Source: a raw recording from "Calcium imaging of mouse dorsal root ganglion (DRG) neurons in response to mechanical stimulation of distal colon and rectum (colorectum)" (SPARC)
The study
Mouse colorectum, spinal nerves and attached T12 to S1 dorsal root ganglia (DRG) are kept ex vivo in warm Krebs solution. The colorectum is stimulated mechanically (distension, mucosal shear), then with chemicals, to characterise afferents and locate them among ganglia.

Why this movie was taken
It is one of many recordings surveying ganglia, not chosen for its content. It shows the T13 DRG of a male mouse, 26.4 weeks, zymosan group. The stimulus, read from the file name, is fluid flow along the colorectal lining; onset times are not recorded. VGLUT2 sensory neurons express GCaMP6f (brighter when calcium rises); only a small share of a ganglion's neurons serve the colon. Widefield. Top: fluorescence, reduced in size. Bottom: same field, aligned, each spot's rise over baseline relative to its surroundings (black none, white 5%), lightly smoothed; it hides field-wide changes, and focus shifts, movement or debris can light it up. 175 frames, 0 to 34.8 s, one in 12 of 2100 kept, so brief events can be missed. Scale not recorded; the record's pixel size and frame rate do not fit this file.

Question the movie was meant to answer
Do any neurons in this ganglion change calcium during the recording with colorectal shear, and if so where and when?

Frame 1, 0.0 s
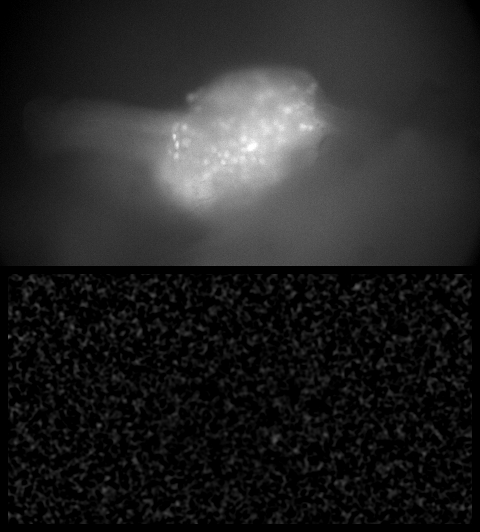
The T13 ganglion holds the cell bodies of sensory neurons. Each is pseudounipolar, with one axon branch running to the periphery and the other into the spinal cord. The ganglion appears as a glowing oval packed with small round somata, with a nerve or root trunk leaving one end and a fainter, narrower continuation at the other.

Fluid shear on the colorectal lining should open mechanically gated channels in the endings of sensitive afferents. Spikes would then travel up the axon and invade the soma, where voltage-gated calcium channels let calcium in and GCaMP6f brightens. From other work, such transients typically rise quickly and decay over about a second or more. Few T13 neurons serve the colon, so one or two responders, or none, would be plausible. Zymosan, used to provoke colonic inflammation, may have altered their sensitivity.

For now the ganglion looks quiet. Its brightest somata, clustered centrally and near both ends, probably differ in GCaMP6f level, resting calcium or depth, so brightness alone does not mean firing. In the change map the ganglion barely differs from the empty bath; one faint patch toward its lower margin is too weak to call a neuron responding. Whether shear has begun is unknown.

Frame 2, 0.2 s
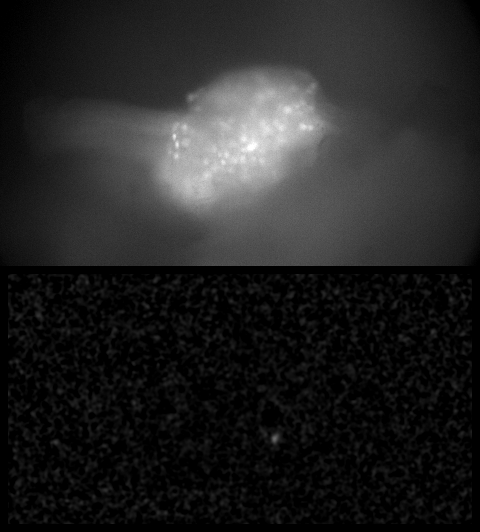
One neuron near the ganglion's lower margin probably holds raised calcium. The faint patch noted at the start is still in the same place and now stands out, compact and about the size of a soma, at roughly 2% above baseline. Its persistence while the surrounding speckle changes makes it more credible than the first note allowed. Because it was already faintly present at 0.0 s, the rise may have begun before recording, and its onset cannot be tied to shear.

The cell has probably fired a few spikes, letting calcium in through voltage-gated channels. A small signal would fit weak firing, or a deeper soma whose change is diluted by out-of-focus light. The brightening is too slight to see by eye in the fluorescence, but measured against its surroundings the soma itself is about 3% above its lowest level, and the tissue has not moved. A local focus change is not fully excluded; a rise and decay confined to this soma would favour a transient. No other soma stands out.

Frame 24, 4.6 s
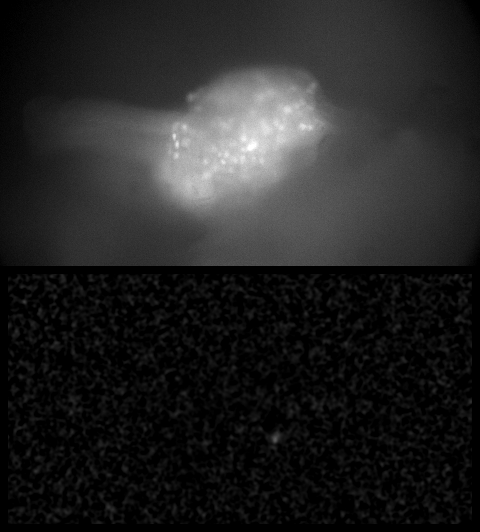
The neuron near the lower margin holds its calcium raised for more than four seconds and loses it only slowly. Its signal peaks near 2.5% at about 1 s and eases to roughly 1.7% by 4.6 s. The soma brightens and eases to match in the fluorescence, by about 4% and then 3%, and the tissue does not drift, so an offset from tissue movement is unlikely. A few spikes alone would not explain it, since GCaMP6f in a soma would normally have largely recovered by now. Keeping calcium raised this long would probably take continued low-rate firing or slow clearance.

A second neuron, close to the bright central somata, shows weak, brief activity. A faint, diffuse signal of under 1% is there at 0.6 to 1.0 s, and a clearer one returns at 3.6 s, reaches just over 1% at 3.8 s and is nearly gone by 4.6 s. Two appearances at one place suggest small transients from a few spikes each, although each is weak. The other somata stay quiet, so nothing yet indicates a shear-driven volley.

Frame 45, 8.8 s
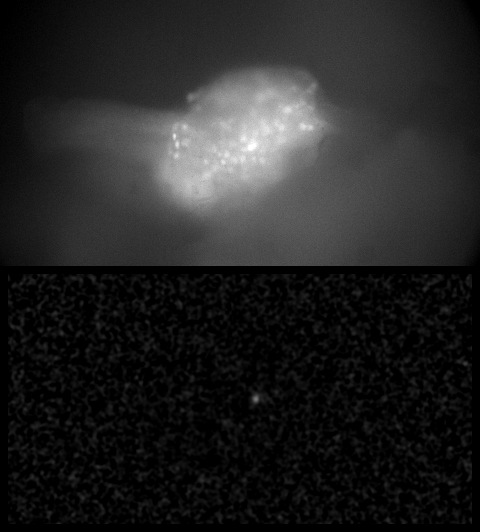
The neuron near the lower margin has now let its calcium fall, and the neuron just beside the brightest central somata is repeatedly active. The lower cell stays near 1.8% to about 5.6 s, is down to 1% by 6.6 s and is lost in the background by about 7.6 s. The whole return takes two seconds, which fits low-rate firing that tapers off, or slow clearance of a long calcium load.

The central cell rises from 4.8 s to roughly 2.4% at 5.6 s, is fading by 6.0 s and is gone by about 7 s. It rises again from 8.2 s at the same place and is a little over 2% at 8.8 s. With the weaker appearances before 4.6 s, this recurrence points to separate short bursts of spikes. A third, weaker site near the lower margin on the trunk side, at about 1%, comes and goes with the central cell's burst at 5.2 to 6.4 s. At 8.8 s a cell beyond the brightest somata, away from the trunk, is just emerging.

The central cell returns without the lower cell, so a shift of the whole ganglion is unlikely. The neurons overlap only in part, which could be spontaneous or shear-evoked activity.

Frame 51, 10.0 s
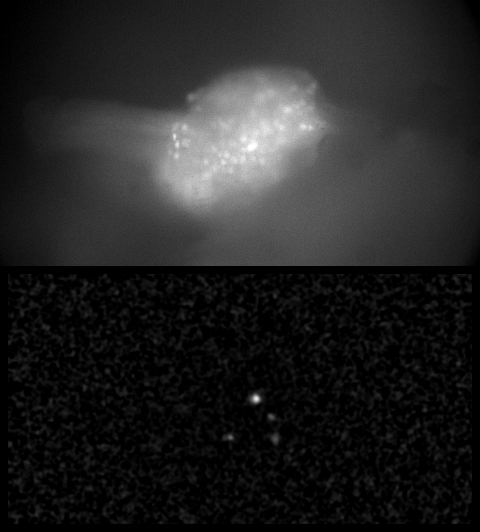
Several neurons are now firing close together, the first sign of wider shared drive in this ganglion. The central neuron pauses near 1.7% at 8.4 to 8.6 s, then climbs to about 5% by 9.6 to 9.8 s and eases to about 4% at 10.0 s. That build-up over a second fits a train of spikes, each admitting more calcium before the last load is cleared. The cell beyond the brightest somata, away from the trunk, reaches about 2% at 9.2 s and soon starts to fade. Near the lower margin two familiar cells fire again: the trunk-side cell that was weakly active at 5.6 s rises from about 9.0 s to nearly 2%, and the neuron that was raised at the start rises from 9.2 s and is still strengthening at 10.0 s. By then the trunk-side spot is lengthening toward the trunk, as if an adjoining soma were joining in.

Staggered onsets and separate time courses in scattered, soma-sized spots argue against tissue shift. Shear reaching endings of different position or threshold could produce this, as could a gut contraction. Coupling between neurons is possible, but most of the spots are well separated. Without stimulus timing, the cause remains open.

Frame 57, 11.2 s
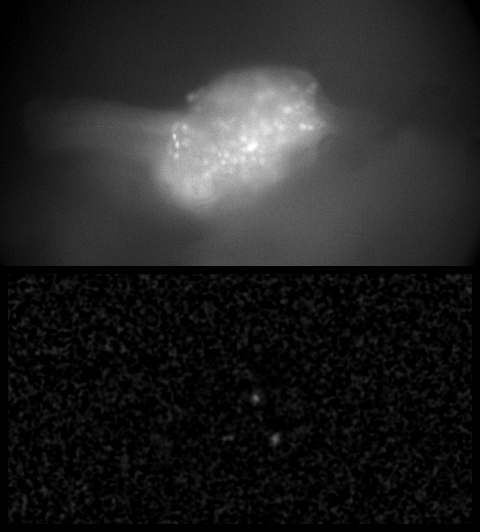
The burst is ending neuron by neuron, which suggests that most of these cells have stopped firing or slowed sharply. The central neuron's easing at 10.0 s proves to be a dip between two bursts of spikes: its signal returns to nearly 5% at 10.4 s before the true decline. It then falls smoothly to roughly 2% by 11.2 s, halving in about half a second. That fits pumps and buffers clearing calcium and GCaMP6f releasing it once spikes stop, and no step suggests a tissue jump.

The cell beyond the brightest somata is lost by about 10.8 s. Near the lower margin the trunk-side spot resolves into two adjoining cells: the first is already fading after 10.0 s while its trunkward neighbour reaches about 1% at 10.2 to 10.6 s, and both remain near 1% at 11.2 s. The other lower neuron stays near 1.7%, probably because it keeps firing at a low rate or clears calcium slowly, as it did earlier.

One more cell, on the trunkward side of the brightest somata, shows a weak signal of under 1% from 10.6 s. A brief stimulus, or endings that adapt at different rates, could explain these separate courses, but so could independent spontaneous bursts, so shear remains unproven as the cause.

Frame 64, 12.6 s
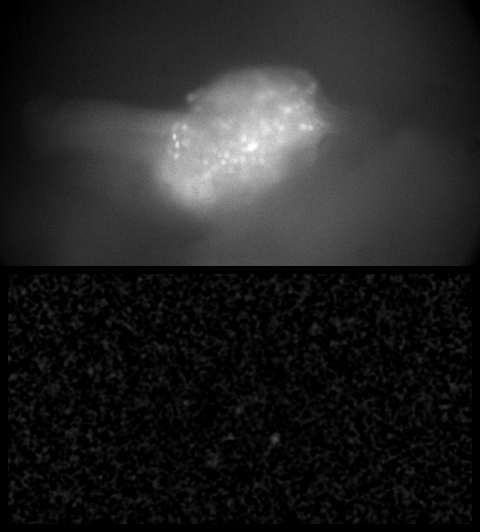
The central neuron has almost finished its recovery, leaving one lower neuron as the only clear holdout of the burst. The central cell dims to about 1% by 11.6 s and to a lingering trace by 12.6 s, with no second rise, as expected if spiking has stopped and calcium is being cleared. The adjoining trunk-side pair near the lower margin stays near 1% until about 11.6 s and is down to background by 12.2 s; a faint hint there at 12.6 s is too weak to call renewed firing. The weak cell on the trunkward side of the brightest somata fades and is faintly back at 12.6 s.

The holdout is the neuron that was raised at the start of the recording. It eases only slightly, from 1.7 to 1.3%, and outlasts its neighbours by about a second. Sparse continued spiking, perhaps from a slowly adapting ending, could explain this. Slower clearance, or dilution by light from deeper tissue, is as likely, since its first decline was also slow.

From about 11.6 s a dim, diffuse patch emerges near the lower margin on the trunk side. It could be a deeper soma starting to respond, blurred by scatter, or a slight local focus shift. Its persistence will decide.

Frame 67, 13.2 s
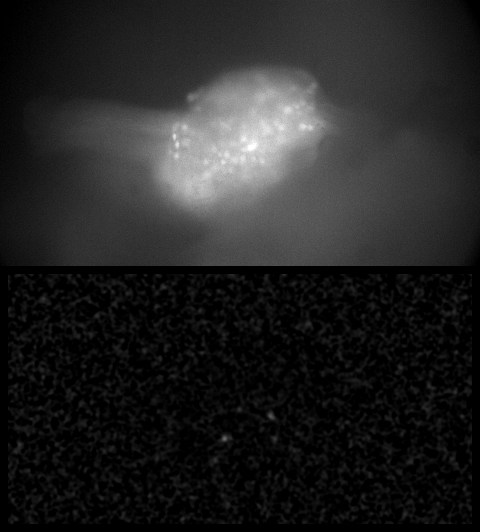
A second round of firing is starting just as the last holdout of the first burst lets go. Near the lower margin on the trunk side, calcium climbs from 12.8 s to about 2% at 13.2 s. The peak lies about a soma's width trunkward of the cell that led there in the first burst, which persists as a weak shoulder, so the trunkward neighbour of the pair now leads. Beyond the brightest somata, away from the trunk, the neuron that fired at 9 to 10 s fires again: it appears faintly at 13.0 s and reaches about 1.5% at 13.2 s. The cell on the trunkward side of the brightest somata also stays weakly raised, near 1%.

The holdout falls to about 1%, as expected if its sparse spiking has stopped. These opposite changes argue against a ganglion-wide shift. The diffuse patch has not grown, which weakens the idea of a deep soma starting to respond.

Near-simultaneous onsets in two cells suggest renewed common input, perhaps shear or a gut contraction, but coincidence remains possible.

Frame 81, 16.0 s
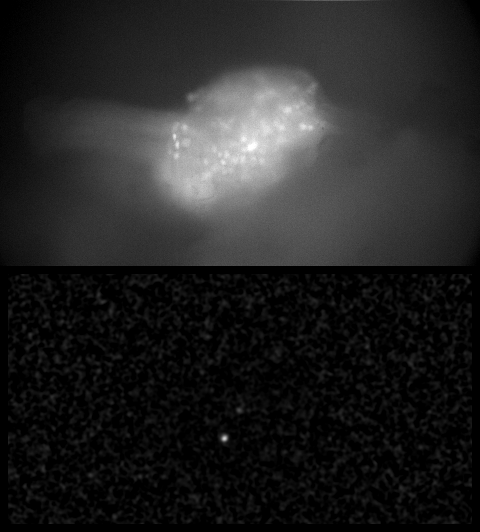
The second round has broken up into separate bouts, with one neuron now firing strongly. The cell near the lower margin on the trunk side first falls to about 1% by 14.2 s, then climbs smoothly from 14.6 s to roughly 4% at 16.0 s. A rise lasting more than a second suggests a fresh train of spikes loading calcium faster than pumps clear it. Its spot is now compact and lacks the earlier shoulder, so a single soma drives this rise.

The neuron beyond the brightest somata, away from the trunk, peaks near 3% at 13.6 s and is lost by 15.0 s. A cell on their trunkward side peaks near 2% at 14.2 s, fades, and faintly returns at 16.0 s. The former holdout has recovered.

These offset cycles weaken the 13.2 s case for one common drive. Independent spontaneous bursting, or shear and contractions reaching endings at different moments, would fit better.

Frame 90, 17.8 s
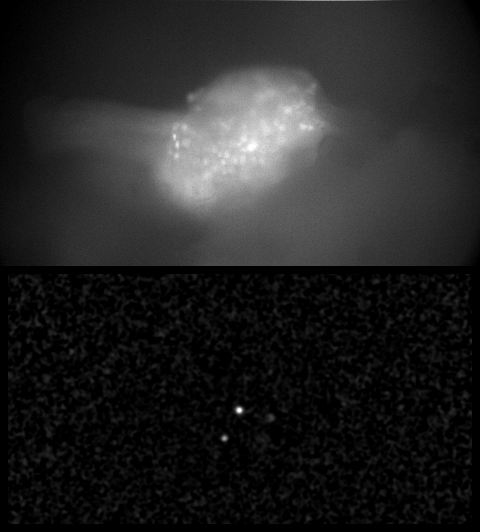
The neuron on the trunkward side of the brightest somata has entered a strong bout of firing, while the lower cell probably drops to a slower rate without stopping. The trunkward neuron's faint return at 16.0 s was the start of this rise: it stays weak to 16.4 s, climbs steeply from 16.6 s, and reaches the 5% ceiling by 17.2 s. The fluorescence itself is not clipped here and keeps climbing, to between 7 and 8% by 17.8 s, so the spike train is still loading calcium faster than it is cleared.

The lower cell peaks near 5% at 16.4 s, falls to about 3% by 16.8 s, then nearly holds. With the half-second halving seen after the first burst, it would be near 1% by now had spiking stopped.

Away from the trunk, the neuron that fired at 9 and 13 s is starting again: a faint, uneven signal appears at its site from 17.2 s and passes 1% by 17.8 s, with a matching rise in the fluorescence. The handover between two cells again suggests separate drives, although overlapping activity leaves a shared stimulus with different delays possible.

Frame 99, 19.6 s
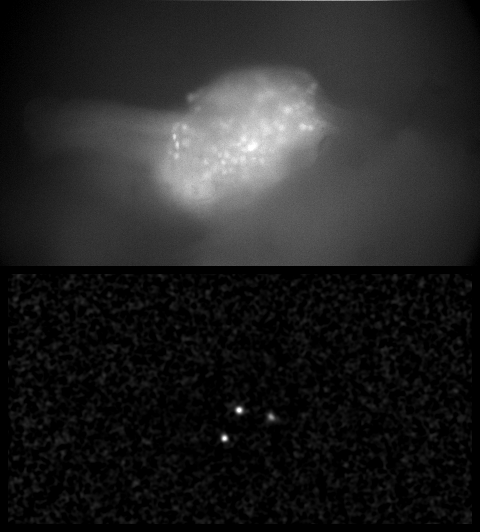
Three neurons are now active together, two of them strongly, so the handover described at 17.8 s has become sustained co-activity. The lower cell leaves its plateau of about 3% after 18.0 s and climbs to about 5% by 18.8 s, then holds. That fits a slow spike rate that speeds up again, and it supports the reading that this neuron never stopped. The trunkward cell stays at the ceiling, but its fluorescence peaks near 8% at about 18.5 s and eases to between 6 and 7% by 19.6 s, so it is still firing but probably more slowly. In other work on this preparation, GCaMP6f separates single spikes only up to about 4 Hz, and faster firing shows as a raised level (PMC6513768).

Away from the trunk, the third neuron hesitates near 1% to 18.4 s, then strengthens to about 3% by 19.6 s. This delayed growth beside its neighbours, at a site that has fired twice before, fits a soma speeding up. Its uneven, elongated outline could mean an adjoining cell as well.

The overlap makes shared drive, such as shear or a gut contraction, more plausible than at 17.8 s. The staggered rises still allow independent bursting.

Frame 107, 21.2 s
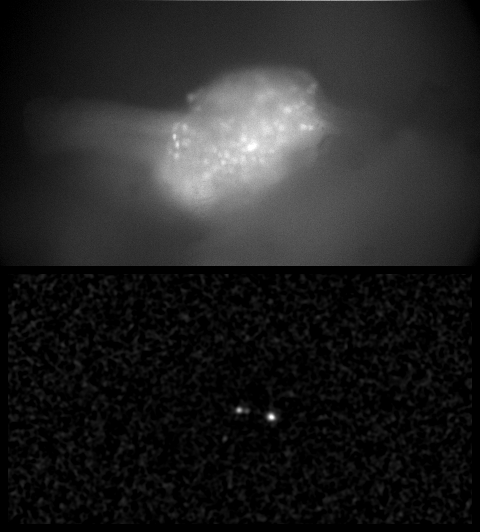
The trio's shared activity is breaking up: the lower cell has all but stopped firing, the trunkward cell has slowed, and the neuron away from the trunk is still speeding up. The lower cell begins to dim between 19.8 and 20.0 s and keeps falling to about 1% by 21.2 s, halving in roughly 0.7 s. That is a little slower than the central cell after the first burst, so it is either simple clearance or firing that tapers briefly. The trunkward cell, already easing in the fluorescence, drops below the ceiling and holds near 3.5%, so continued spiking probably replaces part of the calcium it clears.

The third neuron climbs to just over 4% at 20.2 s, pauses for about half a second, then reaches about 5% at 21.2 s, and its spot becomes compact and rounder. This favours one dominant firing soma over the pair considered at 19.6 s, with spiking that speeds up in steps.

From about 20.4 s a weak spot, near 1.5%, persists beside the trunkward cell on its side away from the trunk. It grows while the trunkward cell dims, so it is probably an adjoining neuron and not scattered light. The paired decline of the two earlier leaders hints at weakening common drive, but the third cell's opposite course leaves independent bursting equally open.

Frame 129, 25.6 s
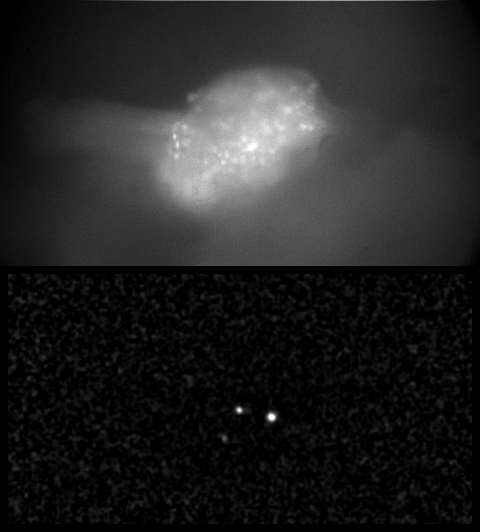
The neuron away from the trunk has settled into sustained firing, while the trunkward cell fires in repeated bouts. The former sits at the 5% ceiling in every view from 22.0 to 25.6 s; in the unclipped fluorescence it levels off at about 10% above its resting level. With clearance halving a soma's signal in roughly half a second to a second, only continued spiking would readily hold it there. The trunkward cell dips to about 3% at 22.0 s, recovers to near 5% by 23.2 s, dips again to about 4% at 24.4 s and peaks once more at 25.0 to 25.2 s. These returns count against the weakening common drive suggested at 21.2 s.

The lower cell flickers up at 22.0 s, is lost by 23.4 s, and returns from 24.6 s to about 2% at 25.2 to 25.4 s, so it fires in brief, weak bouts between quiet spells. The neuron adjoining the trunkward cell fades, then shows about 1.3% again at 24.0 to 24.4 s. A diffuse patch near the lower margin returns where it lay at 12.6 s, strongest at 22.0 s, which makes an out-of-focus soma somewhat more likely than before.

Tonic and intermittent firing side by side could reflect endings that adapt differently to shear, or independent spontaneous activity.

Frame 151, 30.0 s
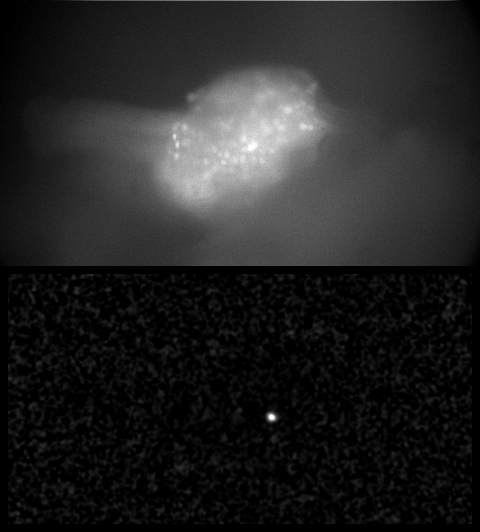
The ganglion has narrowed from shared activity to one neuron firing persistently. The neuron away from the trunk stays at the ceiling in every view to 30.0 s, about eight seconds in all. Its fluorescence eases only from about 10.5 to 9.5% above rest, so continued spiking still best explains the hold.

The trunkward cell declines steadily from about 26.4 s, reaching roughly 2% by 27.8 s and 1% by 29.2 s. Halving takes about 1.5 s, some three times as long as in the first burst, so its firing probably tapered off, although clearance may be slower after a long calcium load. The lower trunk-side cell's weak bout is largely over by 26.4 s.

The lower neuron that was raised at the start of the recording fires again, weakly. Its signal returns at the same place from 27.6 s, holds near 1.4% from 28.0 to 29.4 s and is fading at 30.0 s, its third bout. A diffuse patch near the lower margin brightens at 27.8 to 28.4 s where it lay at 12.6 and 22.0 s. This recurrence at one place favours an out-of-focus neuron, although local focus change is not excluded.

One tonic cell among quieter neighbours could be a slowly adapting afferent under continuing shear, or a spontaneously active neuron.

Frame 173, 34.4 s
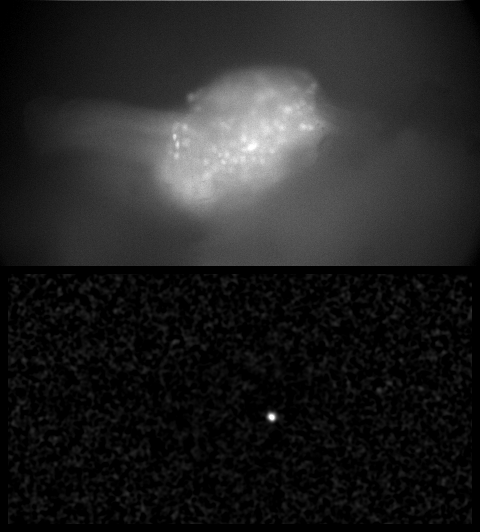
The neuron away from the trunk keeps firing alone while the rest of the ganglion falls quiet. Its GCaMP6f signal is at the ceiling in every view to 34.4 s, more than twelve seconds in all. In the unclipped fluorescence it forms an almost flat plateau, between about 9 and 10.5% above rest, with only slight waxing and waning and no lasting decline beyond the small easing seen by 30.0 s. When the other active cells stopped, their signals halved within about half a second to two seconds, so a steady spike train that keeps admitting calcium remains the best explanation. A calcium load that this cell cannot clear, as in a stressed or injured soma, would also give a flat plateau, but the same cell recovered from its bouts at 9 and 13 s.

The trunkward neuron's last trace has gone. The lower trunk-side cell gives one weak flicker, under 1%, near 30.4 s, and the early lower neuron lingers at a similar level until about 31.4 s; neither restarts clearly.

Several neurons have therefore changed calcium in this recording, but without stimulus times, neither their bouts nor this tonic activity can be assigned to shear.

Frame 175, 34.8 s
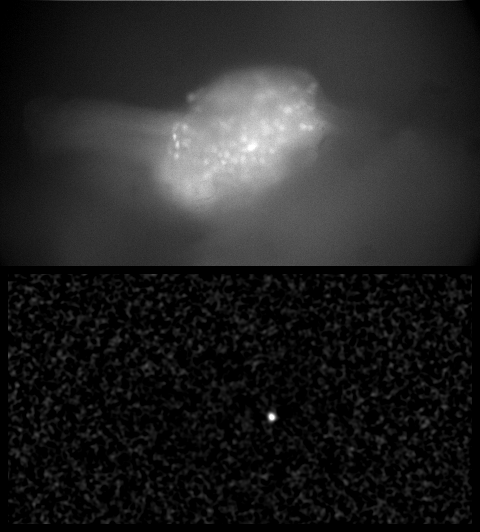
The ganglion does not visibly change over these last 0.4 s. The neuron away from the trunk still holds its GCaMP6f signal at the 5% ceiling, and its saturated core stays essentially the same size. The background speckle strengthens slightly at 34.8 s, but it does so over the empty bath as well as the tissue, so it is noise and not a new volley. The lower, central and trunkward neurons remain silent.

The recording therefore ends with this cell still loaded with calcium. Recovery from this long bout, the best test between continued spiking and failed clearance, is never seen. The other active neurons did recover, and so did this one after its brief bouts at 9 and 13 s, so its calcium clearance worked earlier and persistent firing remains the likelier reading. Whether it is a slowly adapting colorectal afferent or a spontaneously active cell would take stimulus times or a second, matched shear trial to decide.

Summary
Pseudounipolar sensory neurons in the T13 ganglion carry spikes from peripheral endings past their somata, where calcium entry brightens GCaMP6f. Here a handful of scattered somata changed while most stayed quiet. One lower soma, away from the trunk, was raised from 0 s to about 7 s, again at 9–13 s and weakly at 27.6–30 s. The central neuron fired weakly from the first seconds and at 5.6 s, then in a double burst peaking near 5% at 9.6 and 10.4 s as three others rose. It then halved in about half a second, as expected if spiking stopped and calcium was cleared.

From about 13 s activity passed between cells. The lower trunk-side neuron climbed at 14.6–16.4 s and again at 18–19.8 s. The trunkward neuron reached the map's ceiling by 17.2 s, fired in bouts, and faded slowly after 26 s. The neuron away from the trunk fired briefly at 9 and 13 s, restarted from 17 s, and stayed at the ceiling from about 21.5 to 34.8 s, finally alone. Its fluorescence held an almost flat plateau about 10% above rest.

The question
Partly answered. Yes, neurons change calcium: six soma-sized sites in the central and lower ganglion, and probably a weak seventh beside the trunkward cell. The 10.0 s frame shows the joint burst (about 9–12 s), 16.0 s the lower trunk-side cell, 21.2 s the trunkward cell with the neuron away from the trunk, and 34.8 s that neuron still raised. The tissue does not drift, and the somata brighten in the fluorescence as well as in the change map, so movement is not the explanation.

Whether shear caused any of this is not answered: onset times are missing, there is no control period, and the somata are not identified as colorectal. Two of the sites are not specific to shear. The central and early lower neurons are also active in a recording of this ganglion at the same layer whose file name suggests distension. There, the central cell again fires in short bursts. In that recording the tonic, trunkward and lower trunk-side cells are silent, which makes them the better shear candidates, though one trial each cannot separate this from chance. Colorectal mucosal afferents are generally silent at rest and answer stroking with a brief burst, and afferents answering both stretch and mucosal distortion are described in the pelvic but not the splanchnic pathway (PMC6288476), which is the one that reaches thoracolumbar ganglia. Spontaneous firing is therefore a serious alternative for the cells active under both stimuli. Durations depend on the labelled times, as the frame rate on record does not fit this file.

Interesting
1. The persistent neuron goes from two brief transients, from which it recovered, to about thirteen seconds at the ceiling. It could be a slowly adapting or sensitised afferent, an ectopically firing soma, or a cell failing to clear calcium. Sustained elevation is nearly certain, its cause unknown. Timed shear on and off and nerve block between gut and ganglion would separate these; lidocaine on the nerve has shown that spontaneous DRG activity in inflamed mice arises in the periphery (PMC11017743).

2. Adjoining neurons are active close together: the lower trunk-side pair at 10.0 s and the trunkward pair at 21.2 s. In other work, colonic inflammation increases gap-junction coupling among satellite glia, which appears to add to neuronal excitability (PMC4602093). Here the members of each pair follow different courses: one lower cell leads and the other later fires almost alone, and the trunkward cell's neighbour rises as it dims. That argues against scattered light and gives little support to strong coupling. Confidence is low. Confocal imaging with a gap-junction blocker would test it.

3. The clear responders lie in the central and lower ganglion, with none among the bright somata at either end. This grouping is not a fixed property of the ganglion: in the distension recording at the same layer, cells nearer the trunk end, the upper part and the far end are active. Which neurons fire therefore changes between recordings, through stimulus, timing or spontaneous variation. Repeated trials of each stimulus, with retrograde tracing from the colorectum, would tell which.

